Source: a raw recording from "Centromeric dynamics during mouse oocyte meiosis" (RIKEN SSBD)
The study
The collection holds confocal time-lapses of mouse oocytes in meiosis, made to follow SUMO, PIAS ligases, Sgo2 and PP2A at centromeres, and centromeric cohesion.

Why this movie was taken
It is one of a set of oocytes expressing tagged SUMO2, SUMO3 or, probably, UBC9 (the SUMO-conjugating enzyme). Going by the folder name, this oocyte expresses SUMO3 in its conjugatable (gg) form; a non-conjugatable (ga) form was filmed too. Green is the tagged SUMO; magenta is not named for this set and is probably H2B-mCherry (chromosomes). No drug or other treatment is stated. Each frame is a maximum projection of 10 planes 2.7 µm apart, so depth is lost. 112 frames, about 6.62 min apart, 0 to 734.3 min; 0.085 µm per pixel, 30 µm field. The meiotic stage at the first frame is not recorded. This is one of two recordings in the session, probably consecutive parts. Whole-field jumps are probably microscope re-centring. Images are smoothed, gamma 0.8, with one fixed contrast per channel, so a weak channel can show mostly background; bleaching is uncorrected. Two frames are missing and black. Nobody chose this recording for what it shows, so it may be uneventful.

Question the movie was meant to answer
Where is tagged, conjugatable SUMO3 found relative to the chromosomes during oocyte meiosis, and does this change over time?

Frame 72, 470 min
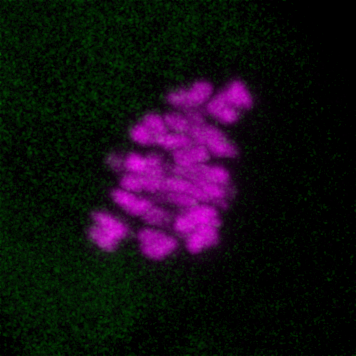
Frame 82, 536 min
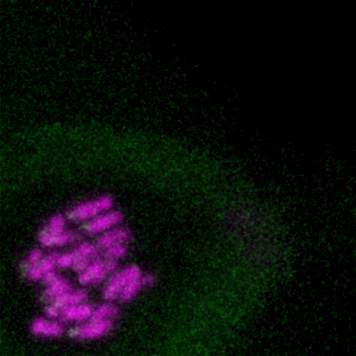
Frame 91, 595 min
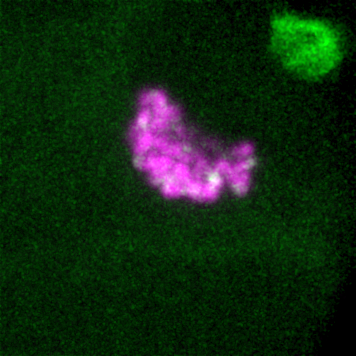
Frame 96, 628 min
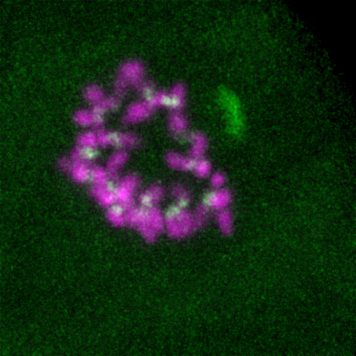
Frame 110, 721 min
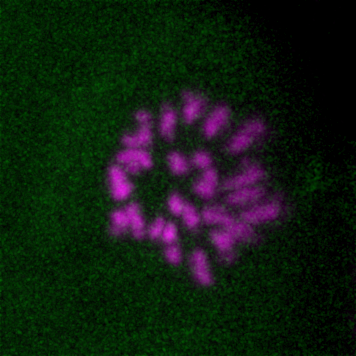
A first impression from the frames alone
Chromosomal SUMO3 is transient: it appears before homologues separate and fades while dyads are still organising. Seen: no chromosomal foci are clear to 470 min; weak foci appear at about 483-503 min, before separation at about 529 min. Speckles are clear at 582-602 min, discrete and often paired foci at 628 min, fewer at 648 min, and almost none at 708-734 min. Diffuse SUMO3 remains higher at the end than at the start, so loss of free tag hardly explains the late loss. Inference: conjugation or binding at centromeres probably peaks from anaphase I through prometaphase II and is then reversed, for example by a SENP protease. This differs from reported endogenous SUMO-2/3, which stays on chromosomes through metaphase II, so isoform, tag or sensitivity may matter.

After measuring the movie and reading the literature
Tagged SUMO3 marks chromosomes briefly around first division
In one living mouse egg, the tagged protein SUMO3 builds up on the chromosomes shortly before and during the first meiotic division, gathers into small spots, and falls below detection within about two hours although the cell still holds plenty of it; the build-up was also seen in two other eggs, more weakly in one.

When a mouse oocyte separates its homologous chromosomes, it must keep sister chromatids joined at their centromeres until the second division. In this oocyte, tagged SUMO3 visits the chromosomes at just that time. No centromere marker, usable non-conjugatable control or perturbation is available at this stage, so site, chemistry and mechanism remain untested.

Through most of meiosis I the chromosomes carry no detectable SUMO3 (frames 11-72). Faint spots then appear on the still-paired bivalents: 7 of 8 frames in 73-80 pass a shift control that 4 of 48 earlier frames pass by chance. Homologues part at frame 81. Chromatin turns green throughout, and by frames 94-96 the signal has condensed to bright foci, often paired, on the retained dyads. They dim from frame 97 and are gone by 112. Focus excess runs 0.1, 3.5, 20, 41, 16, 3.9, 0.5, while diffuse SUMO3 ends at twice its earlier level. Signal integrated over the chromosomes rises and falls likewise, so compaction is not the cause. Projection noise would affect ring and shifted copies equally.

The repeat is uneven. A pre-anaphase rise occurs in 3 of 3 oocytes. In the second SUMO3 oocyte it starts about 180 min before separation and outpaces diffuse tag, but the tag rises too, and its movie ends before any loss. In the SUMO2 oocyte it is weak (3 of 8 frames), and although foci form and fade, a small excess persists in metaphase II (12 of 13 frames). Fall to background is therefore 1 of 2. Two earlier SUMO3 recordings also show chromosomal signal soon after envelope breakdown, fading within about an hour, so the late signal is a second appearance.

I take this as transient, probably centromere-proximal SUMO2/3 enrichment (80%). A SENP as the remover is a guess; depleting SENP3 reduced SUMO-2/3 conjugates.

It is not a discovery. The dataset very probably belongs to Ding et al. 2018, whose title names a post-anaphase SUMO pathway maintaining centromeric cohesion, and which a later paper cites for SUMO and PIAS being required after anaphase I. Its text and Fig S1C could not be opened. The nearest paper opened, an antibody study, reports SUMO-2/3 on chromosomes from envelope breakdown to metaphase II, so the gaps seen here may partly reflect tag or sensitivity. What might remain is timing: two waves, the second starting before anaphase.

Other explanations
1. Total tag level. For: L17's diffuse level rises 15 to 39 alongside its chromosomal signal. Against: in the main movie most of the diffuse rise comes after onset, and the foci vanish while diffuse tag stays doubled; in L17 excess/diffuse also rises. About 8% as main cause; it probably helps make the early signal detectable.

2. Compaction, overlap in projection, or depth. For: compacted anaphase chromatin concentrates signal. Against: integrated excess rises about fivefold from 73-80 to 82-90 while integrated H2B falls; H2B scarcely changes during the main decline. About 3%.

3. H2B bleed-through. Against: the same H2B brightness gives no green excess at frames 11-72. Excluded.

4. Bleaching. Against: diffuse tag rises. Excluded as main cause.

5. SUMO bodies (PML-like) beside chromosomes. Against: foci recur at one site per dyad and pair. No marker, so not excluded; about 9%.

6. Loss is only below detection, or peculiar to the tag. For: the SUMO2 oocyte keeps a residue (12 of 13 frames), and antibody work puts SUMO-2/3 on MII chromosomes. This limits the claim to a large fall, not complete removal.

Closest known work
Nearest paper opened: PMC11496499. Endogenous SUMO-2/3 by antibody on chromosomes from GVBD through pre-MI, MI, AI and on MII arms. Same: chromosomal after GVBD and at anaphase I. Differs: fixed cells, and no gap at metaphase I or II.

Nearest result overall: Ding et al. 2018, Curr Biol (not openable; citation verified): same laboratory, stage and factor. What may be left over it is only the timing of onset and loss, which I could not check.

PMC12436617 (opened): cites that result; targets unknown; I saw no SUMO imaging in the passages read.

PMC9194678 (opened): SUMO2/3 and PML around MII chromosomes; SUMO at pericentromeric heterochromatin in growing and NSN oocytes. Fixed, no anaphase time course.

PMC4616058 (opened): SENP3 on the spindle and between separating chromosomes; depletion decreased SUMO-2/3 conjugates overall.

PMC4268692 and PMC6138424 (search abstracts only): C. elegans. Embryonic chromosomal SUMO conjugates rise in metaphase and fall in anaphase; oocyte SUMO-dependent rings leave chromosomes at anaphase onset: opposite phase.

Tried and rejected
The first focus script printed nothing and was rerun. Focus counts alone were weak (14 in, 5 out at frame 72; 24 and 5.6 at 76) and noise-dominated in L17, so the percentile difference and shift control were used. Rank tests for the pre-anaphase rise gave p below 1e-5 in all three oocytes, but consecutive frames are not independent, so they are not relied on. The last L17 window (107-112) includes a bright green body (SD 39) and was not used. The first version called loss repeated in SUMO2; a check shows a persistent residue, so this was narrowed. SUMO3ga stays at GV and is no control. Could the raw-data handling produce the result? Each frame is a maximum projection of 10 planes 2.7 µm apart, smoothed, with one fixed contrast: this can hide weak foci, blur pairing and merge foci from different depths, but noise raised by projection would appear equally in the ring and shifted copies, and fixed contrast cannot create a rise and fall within one movie. Absolute absence at the ends cannot be claimed. Searches for the paper's text failed.

